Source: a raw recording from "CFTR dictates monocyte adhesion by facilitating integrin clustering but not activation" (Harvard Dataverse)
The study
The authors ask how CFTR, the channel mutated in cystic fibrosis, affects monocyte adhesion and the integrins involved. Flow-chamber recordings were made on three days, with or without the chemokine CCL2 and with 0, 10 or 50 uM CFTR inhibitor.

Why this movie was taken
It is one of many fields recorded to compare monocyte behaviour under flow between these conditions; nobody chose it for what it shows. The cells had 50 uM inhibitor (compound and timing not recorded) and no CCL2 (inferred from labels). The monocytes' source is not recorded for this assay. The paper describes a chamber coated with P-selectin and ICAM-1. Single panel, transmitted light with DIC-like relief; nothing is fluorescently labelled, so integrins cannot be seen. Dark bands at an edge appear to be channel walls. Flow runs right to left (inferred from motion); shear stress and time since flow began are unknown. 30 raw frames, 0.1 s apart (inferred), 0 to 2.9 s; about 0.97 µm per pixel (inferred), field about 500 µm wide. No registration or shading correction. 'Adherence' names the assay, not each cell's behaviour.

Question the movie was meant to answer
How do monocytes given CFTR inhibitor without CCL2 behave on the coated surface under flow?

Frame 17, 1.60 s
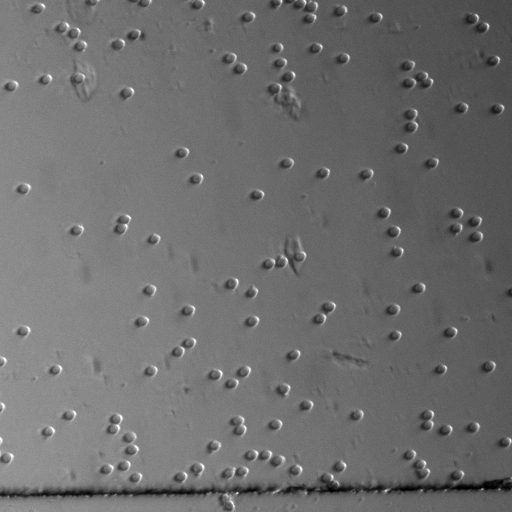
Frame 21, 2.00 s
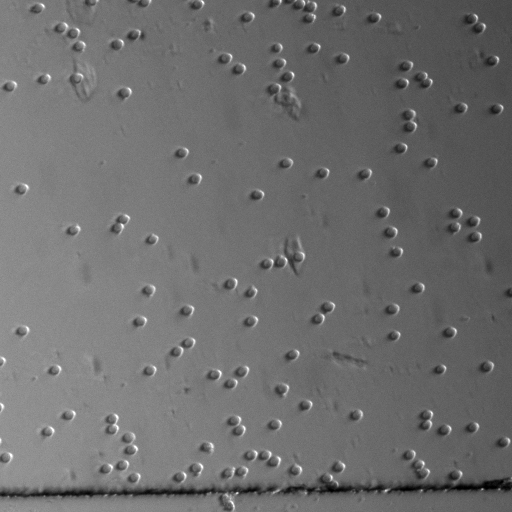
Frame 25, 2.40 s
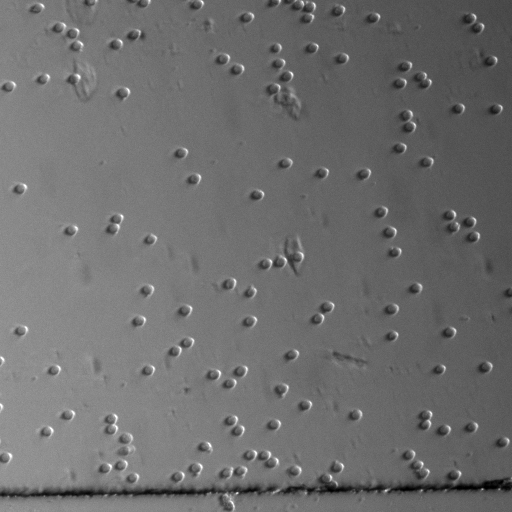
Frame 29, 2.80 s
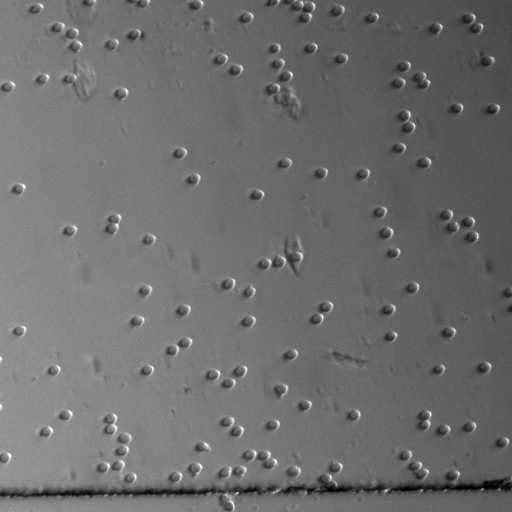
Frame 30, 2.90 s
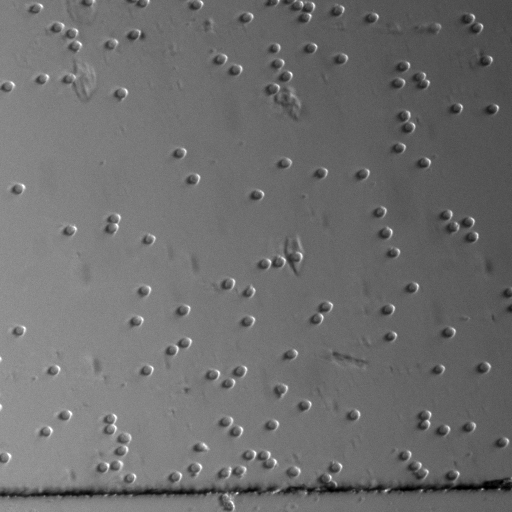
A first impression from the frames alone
A slipping cell turns its surface lumps upstream and is later held with a pointed trailing end. Seen: the lumps keep their places until about 1.8 s. The cell then speeds up gradually to nearly 30 µm/s, its relief blurs, and the lumps shift to its upstream side. It is slowed again by 2.4 s and shows a pointed upstream end through 2.9 s. This is the clearest sign of real rotation in the field. Inference: the lumps may have been on the underside, where rolling carries membrane upstream, and one may now anchor a drawn-out membrane tether. Earlier work describes tethers at the rear of selectin-rolling leukocytes, but not whether a pre-existing lump can be the anchor.

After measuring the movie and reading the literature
Lumpy rolling monocyte lurches past its own lump
In one knobbly white blood cell creeping along a sticky floor, a sudden lurch of about 7 µm carried the body past one of its own knobs, which hardly moved and so ended up on the trailing side; whether it held the cell back is untested.

What could not be established comes first. Whether the cell rolled or swung sideways, and whether the lump or point carried load, cannot be tested in a single top-down view at 0.1 s and about 1 µm per pixel. The one test of a fixed anchor, tracking the tip, came out against it. All that follows concerns one cell and one lurch.

A knobbly monocyte near the lower channel wall creeps at about 0.9 µm/s with little change of outline. Its lower lump already lags slightly, moving 0.64 of the body distance over frames 1-18, so 'the lumps keep their places' is only approximately right. The cell yields gradually, then lurches, peaking at 28 µm/s. From frame 18 to 22 the body advances 7.5 px and the lump 1.3 px; a second method gives 7.1 and 1.7 px. The lump is left on the upstream side and the rear becomes pointed. The new outline persists, and the blur between is close to motion blur.

The second half of the first reading is weaker. The cell has slowed by 2.1 s but keeps moving at about 5.5 µm/s, faster than before, and speeds up in the last frame. Its pointed tip moves too, lagging by less than a pixel until frame 28 and then travelling with the body.

How common is it? I picked out one lagging cell in each of three of five other movies, with and without inhibitor; one may involve a floor speck. A systematic pass was less generous: of 29 measurable lurches in six movies, the lower band moved with a median 0.88 of the body, and only 5 fell below 0.7, the target and at least one touching pair among them. Overall change of shape was also unexceptional: 20% of 324 cells changed more over the same distance. Nothing here bears on CFTR. In one other cell a small spot stays on the floor behind a departing body (frames 17-30), a better candidate for an anchored tail, though debris is not excluded.

The most likely reading is ordinary uneven rolling: bonds at the rear give way and the body turns over a low lump. Rotation of cells on P-selectin (PMC5349612), jumps and pivoting on tethers (PMC4928115) and simulated cells swinging round an attached pseudopod (PMC4474963) are all in print. The source paper could not be read. What remains new is small: following one pre-existing lump from front to back of a real monocyte in a single lurch.

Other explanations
1. In-plane swing (yaw) about an off-centre attachment at the lump, about 20%. For: the lump is to one side and nearly still; off-centre pivoting is described. Against: the upper lumps vanish from the silhouette, though DIC hides some edges. Not separated from rolling.

2. The lump anchors a growing tether, about 12%, overlapping with 1 and with the main explanation. For: pointed rear, about 0.9 px lengthening. Against: the tip creeps and moves with the body in frame 30; the cell is not arrested; a tether of about 0.2 µm is far below one pixel.

3. Debris on the cell or floor, about 5%. Against: the lump moved 1.9 px with the cell in frames 1-18, so it is not simply a floor speck; attached debris that turns with the cell is not excluded.

4. Active reshaping or a new bleb in 0.2 s, about 5%. Against: coincides with the displacement.

5. Imaging or excerpting artefact, under 5%. No drift. The clip is 3 s of a single plane at 0.1 s spacing: two frames carry the whole transition, so a swap of lump identity is possible; DIC relief and top-down projection can hide or create apparent edges.

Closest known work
Nearest for a protrusion as the contact: PMC4474963 (passages read), simulated neutrophils with pseudopods, compared qualitatively with mouse cells in vivo; the pseudopod binds, often by its side, and the cell swings round. Differs: a modelled pseudopod, not a small lump on a rolling monocyte.

PMC5349612 (passages read): rotation tracking of HL-60 cells rolling on P-selectin, v = r·omega, uneven adhesion. Same: marks used to read rotation. Differs: many turns, granules as marks.

PMC4928115 (passages read): neutrophils on P-selectin; tether breaks cause microjumps, anchors trail, off-centre anchors cause pivoting. Differs: labelled, resolved tethers.

PMC8230032 (passages read): review of tethers grown from microvilli and jumps on breakage.

PMC3656870 (passages read): AFM tethers of THP-1 on VCAM-1; no lump.

Left as new: only a pre-existing small lump followed from the downstream to the upstream side of a real monocyte in one lurch.

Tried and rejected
Drift and repeated frames rejected; blur largely explained by motion. First crop was on the wrong cells, corrected in a check. Lump tracker fails in frames 29-30; values not used. Overall shape NCC does not mark the target as unusual. A check: the neighbour chosen as a rigid-translation control was spoiled by an adjacent cell (ratio 1.48) and is not used. The upper-band population measure was judged to have failed: 8 of 8 ratios near zero, including in cells that plainly moved, probably static background or neighbours. Two low-NCC lurches were touching pairs. My earlier reading that the cell was 'mostly dragged' before the lurch is withdrawn because the lump already lags by about 1 px.

